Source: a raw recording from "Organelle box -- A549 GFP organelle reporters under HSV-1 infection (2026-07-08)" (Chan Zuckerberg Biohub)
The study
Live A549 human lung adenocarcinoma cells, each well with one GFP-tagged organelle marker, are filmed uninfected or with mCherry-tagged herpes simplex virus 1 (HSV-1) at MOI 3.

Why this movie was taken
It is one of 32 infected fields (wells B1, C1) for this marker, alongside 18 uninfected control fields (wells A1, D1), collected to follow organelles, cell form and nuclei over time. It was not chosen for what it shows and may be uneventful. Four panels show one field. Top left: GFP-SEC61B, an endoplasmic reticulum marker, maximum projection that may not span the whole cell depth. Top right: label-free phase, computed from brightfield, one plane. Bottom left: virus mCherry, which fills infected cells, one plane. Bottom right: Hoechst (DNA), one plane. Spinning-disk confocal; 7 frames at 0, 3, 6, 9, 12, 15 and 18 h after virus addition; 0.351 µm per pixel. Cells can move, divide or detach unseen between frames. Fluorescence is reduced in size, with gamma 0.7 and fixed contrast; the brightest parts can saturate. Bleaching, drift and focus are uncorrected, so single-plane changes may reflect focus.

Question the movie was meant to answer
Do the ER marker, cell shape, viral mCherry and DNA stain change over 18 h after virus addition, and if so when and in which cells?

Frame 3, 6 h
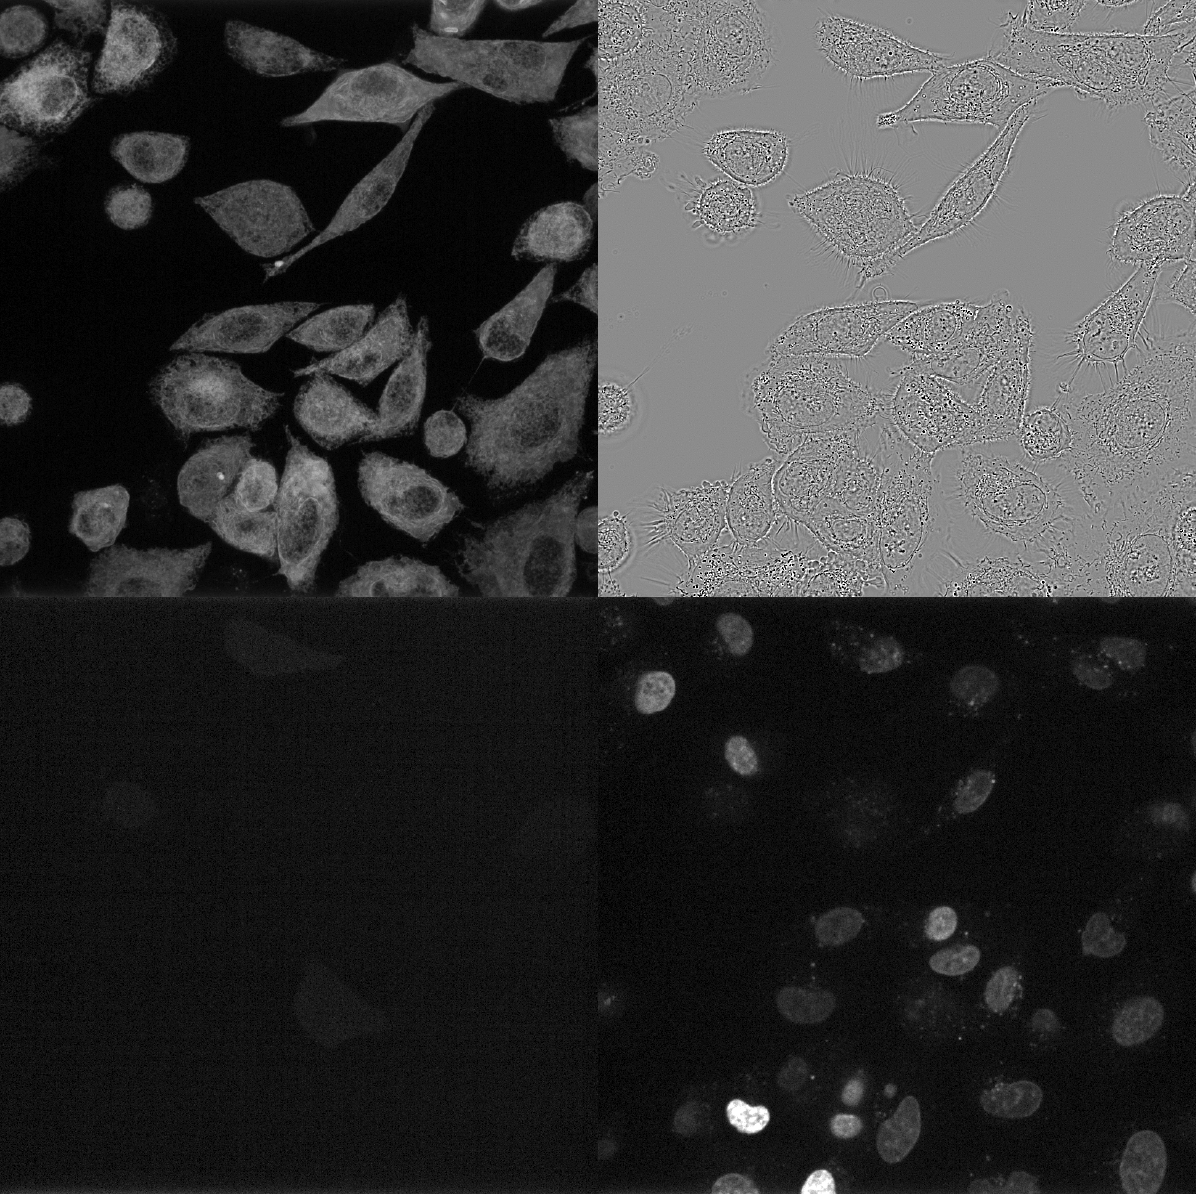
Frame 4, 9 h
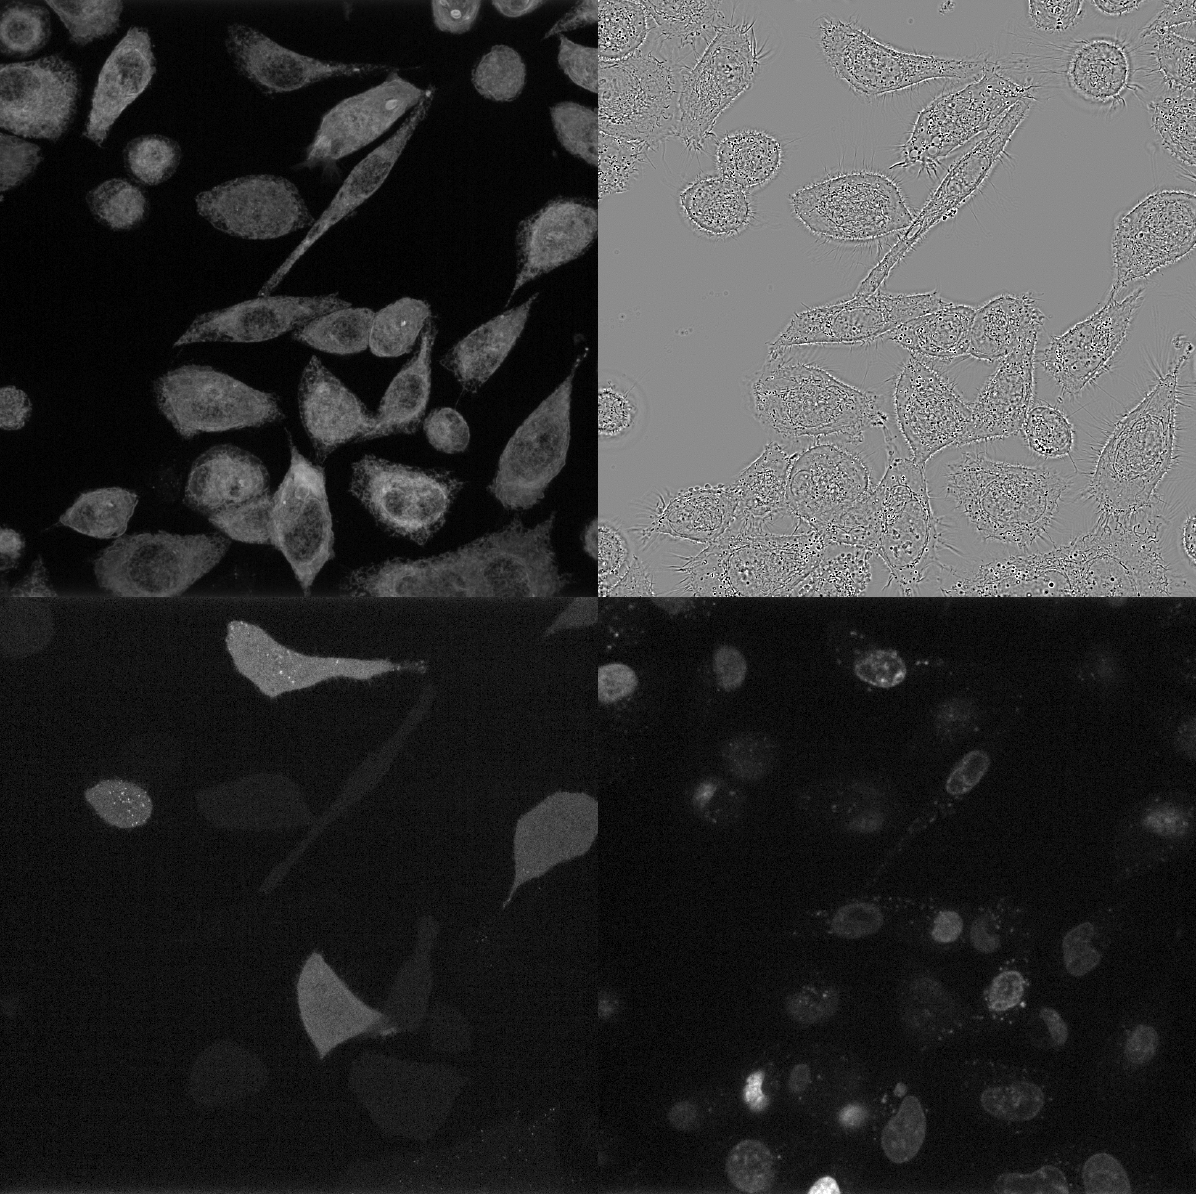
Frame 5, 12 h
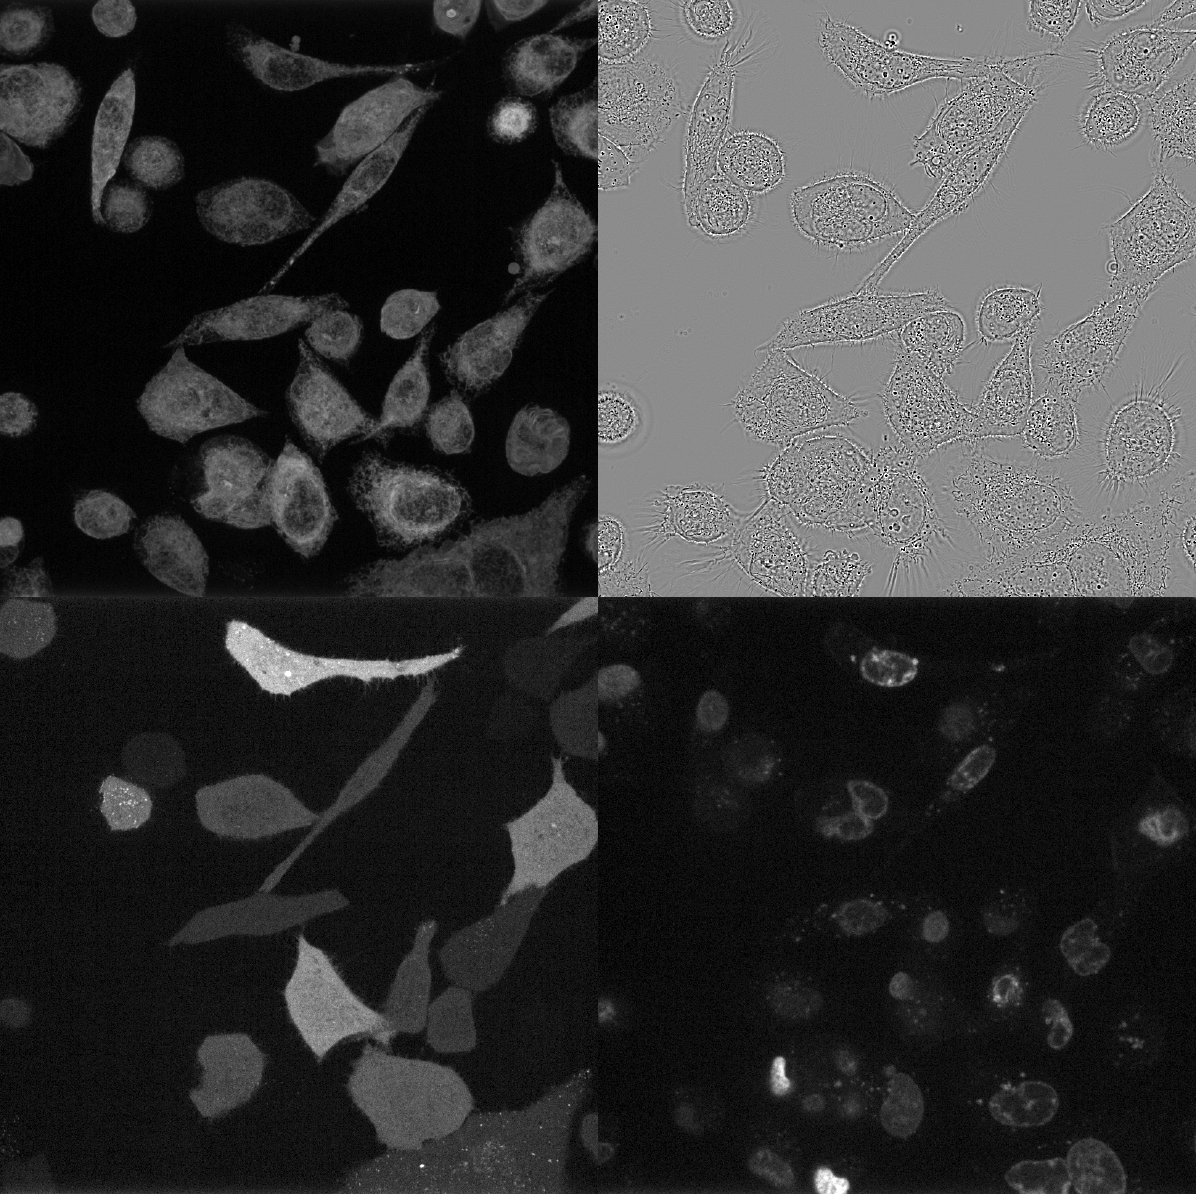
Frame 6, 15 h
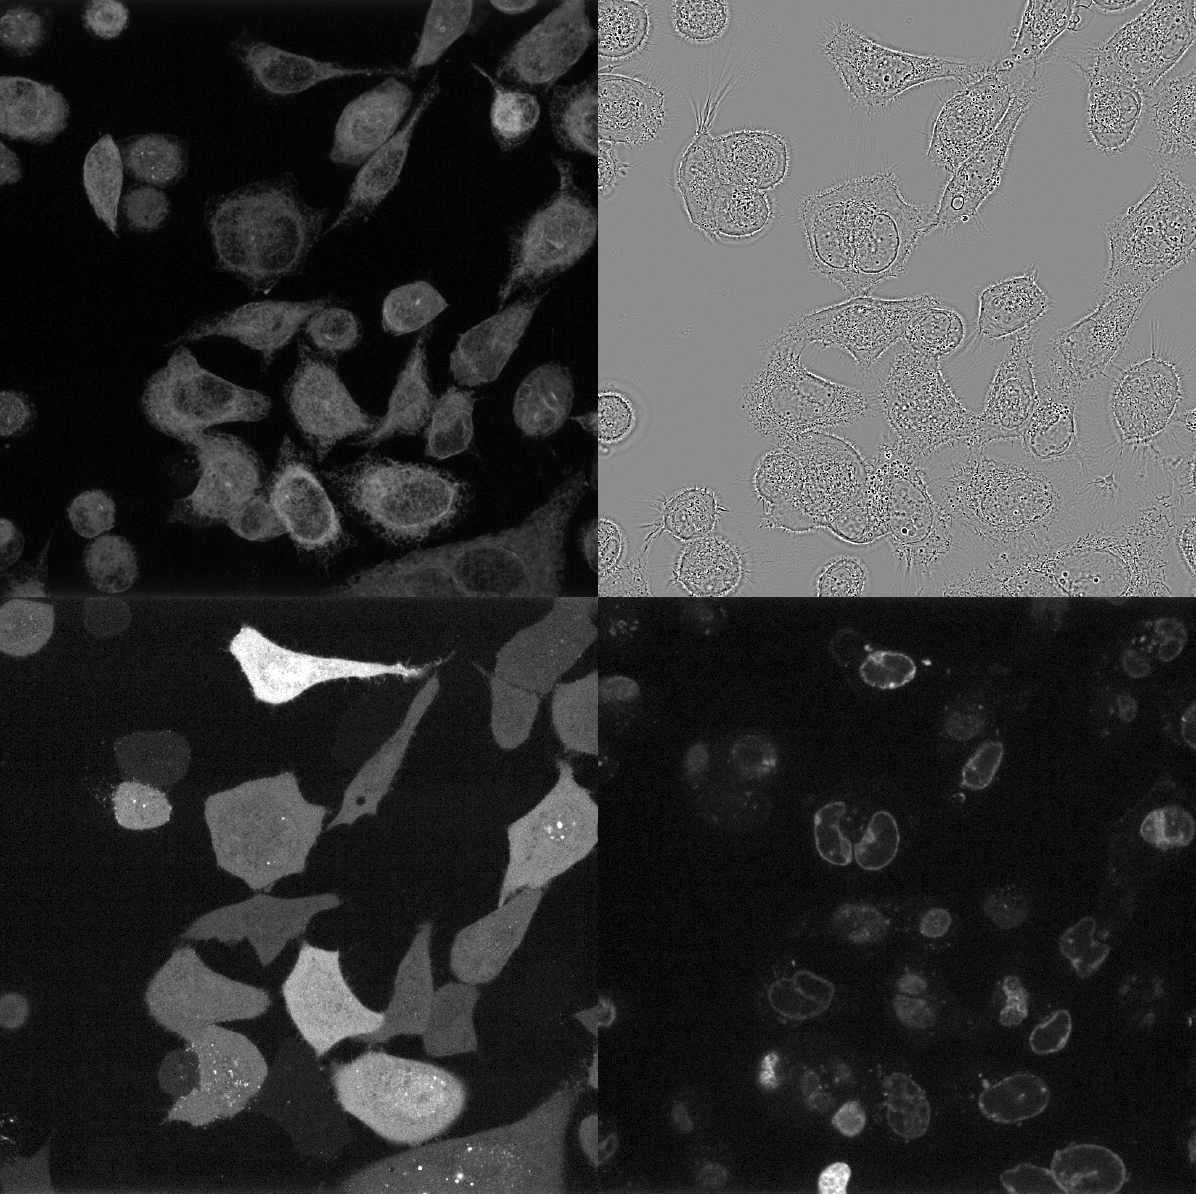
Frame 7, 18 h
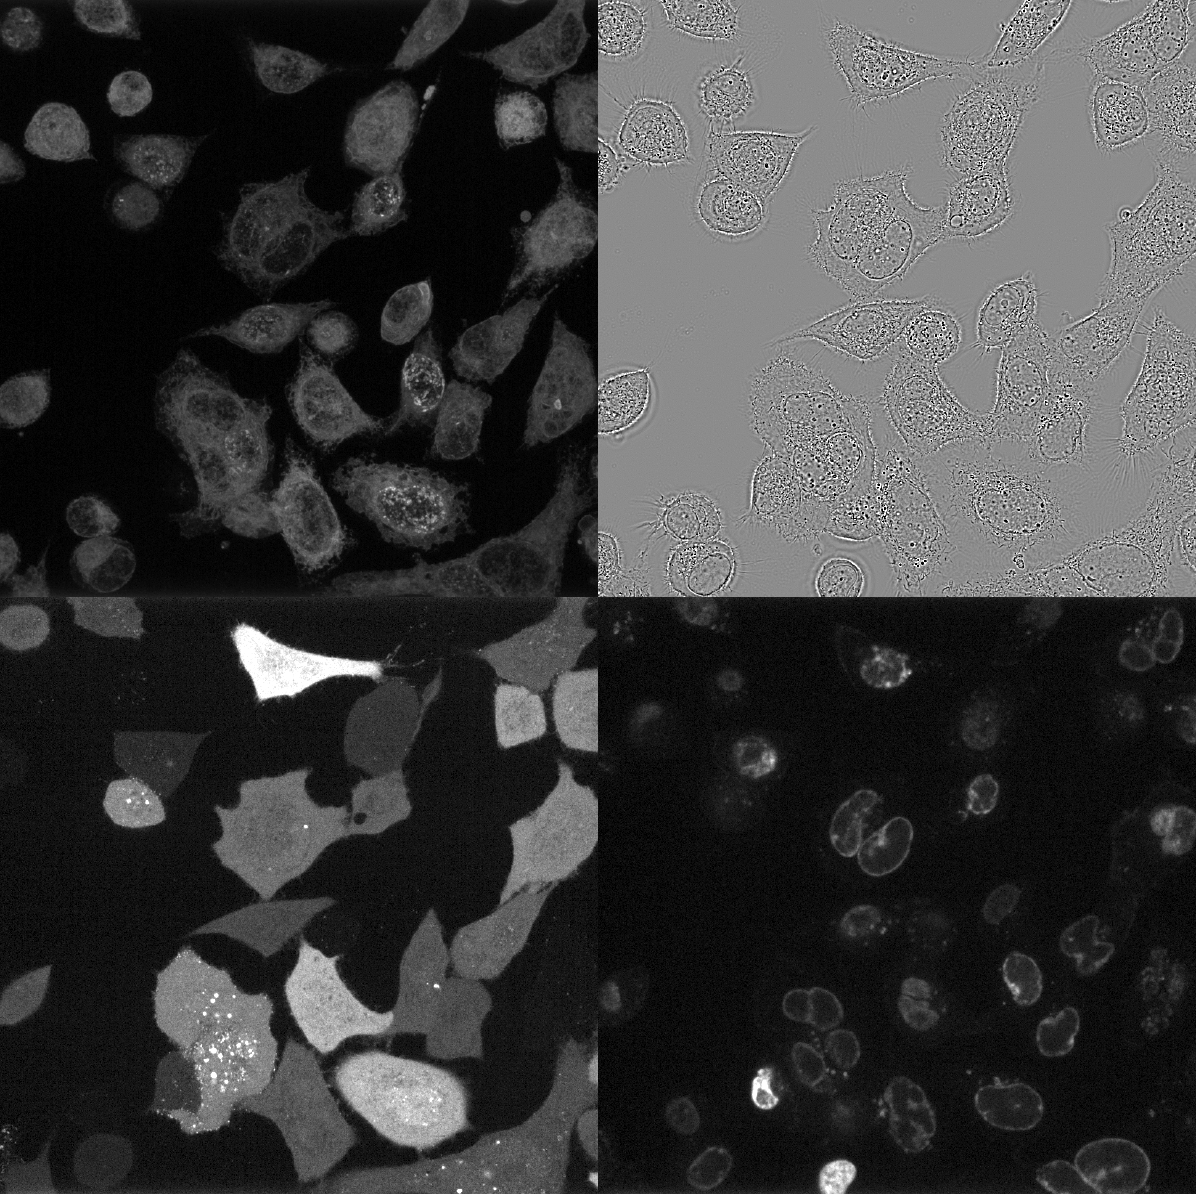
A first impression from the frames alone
A neighbour jumps from no mCherry to near its partner's level, and the pair then looks like one cytoplasm. At 12 h only one of the pair has mCherry. At 15 h the other is already close to its level as they touch, and by 18 h the signal is almost even across both with no boundary in mCherry. Other late entrants in the field start faint. A jump to the partner's level is better explained by cytoplasmic mixing than by new expression. HSV-1 glycoproteins can drive fusion (established knowledge); fusion in this pair is inference, and overlap remains possible.

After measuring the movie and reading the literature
Two herpes-infected lung cells probably fused
Two neighbouring herpes-infected lung cells, only one of them red at 12 h, reach the same red level, lose most of the visible border between them and gather their nuclei together by 18 h, which probably means they fused, although no membrane test was made and new red protein must also have been produced.

Whether these two cells share one membrane cannot be tested here: there is no 3D membrane view, no second cytoplasmic colour and only 3 h steps. The one mixing test available went against simple sharing, because the red donor brightened instead of diluting.

What is seen is one pair. At 12 h the lower cell has mCherry of 164, the upper matches a negative cell (24.6 against 24.7), and a gap separates them. At 15 h a neck joins them, with 251 above and 282 below. At 18 h the halves read 382 and 386. The notch fills, phase and ER show no intercellular line, and the four nuclei draw together from 31-34 to 17-22 µm. Outside this body, 3 of 41 touching or near pairs in four infected fields match within 10%, each with a gap or cleft.

Several measurements speak the other way. Large first steps occur elsewhere: 24 to 194 in one cell and 40 to 266 in another, so the jump alone proves nothing. The summed signal grew 4.7-fold in 3 h, beyond what the donor's own pool could supply. The upper nuclei already show marginated DNA, so that cell was probably infected and making its own mCherry. At 18 h a mCherry dip persists between the nuclei, down to 0.72 of the dimmer end along one line, ER remains unequal, and 42 of 58 puncta stay in the lower half. A projection for ER and one plane for mCherry could hide an oblique membrane.

Repetition is modest. In field_B_1_12 two cells with separate ER outlines become one body with gathered nuclei and matched levels of 316/324 and 340/340, though both switched on together and a shallow dip remains. Two others are weak: the main field's top-right pair levels to 141/138 but then diverges to 211/157, and the field_B_1_5 pair keeps a cleft. C_1_10 gave none. Two controls showed no obvious merge by eye, without a tracer.

Fusion of this pair with continued synthesis is about 70% likely; tight apposition with independent onset is the main rival. The cause is untested. The record has no paper and names no strain. The nearest paper opened, PMC5962101, reports that HSV-1 fusion is rare unless mutations or salubrinal provoke it, in other cells and mostly by fixed or flow assays. What remains new is a live view of a known process in an A549 pair.

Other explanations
1. Independent fast onset in an already infected upper cell, then coincidentally equal levels in tightly apposed cells: about 23%. For: large first steps elsewhere, donor not diluted, excess total signal, residual dip, unequal ER, infected-looking nuclei. Against: outside this body only 3 of 41 pairs match within 10%, each with a gap or cleft; outline change and nuclear gathering are left unexplained.
2. Overlap or close packing of unfused cells, seen in 2D: about 5%. For: GFP is a projection and mCherry one plane, so a membrane running obliquely or outside the plane could be missed. Against: even level over both halves, no additive zone.
3. Bridge between unseparated sister cells: about 1%. Against: clearly apart and very unequal at 12 h.
4. Display, saturation or drift artefact: about 1%. Levels are below saturation and controls flat. Focus could exaggerate nuclear rims and area changes.

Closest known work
Nearest: PMC5962101 (opened in passages). It says cell fusion rarely occurs in HSV-1 infections, that mutations in gB, gK, UL20 or UL24 cause syncytia, and that salubrinal makes wild-type virus fuse cells by 12-18 h. Same: fusion of infected cells in this time window. Differs: Vero/BHK cells, drug or mutants, fixed staining or flow cytometry.
PMC10675736 (opened in passages): strain HB94 strongly fuses cells with gathered nuclei, HN19 only a small portion; syncytium assay in Vero cells fixed at 24 h.
PMC13556964 (review, opened in passages): clinical isolates rarely syncytial; syncytial mutants easily isolated in vitro.
PMC10892784 (opened in passages): hyperfusogenic gB of strain ANG, luciferase fusion assay.
PMC12499918 (opened in passages): rapid evolution of syncytial variants in Vero cells.
PMC7948757 (opened in passages): live dual-reporter HSV-1; searched passages report no cell fusion.
Left as new: only a live 3-hourly view of a viral reporter levelling across one A549 pair.

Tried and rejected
Automatic watershed list of late entrants: it merged this pair, and prior level is read at a fixed position so moved cells can count as new; strong cases checked by eye. It counts against the claim that other late entrants start faint.
Donor dilution: negative in this pair.
ER levelling: not seen, and inconclusive because ER is membrane-bound and the projection depends on thickness.
Main-field top-right pair as proof of mixing: rejected as proof because levels diverge again at 18 h.
C_1_10 central cluster keeps level steps; its bright elongated body was already one outline when first faint at 9 h.
B_1_5 bottom pair: kept as weak because a cleft remains.
Nuclear gathering was not measured in unfused or uninfected neighbours, so it has no null distribution.

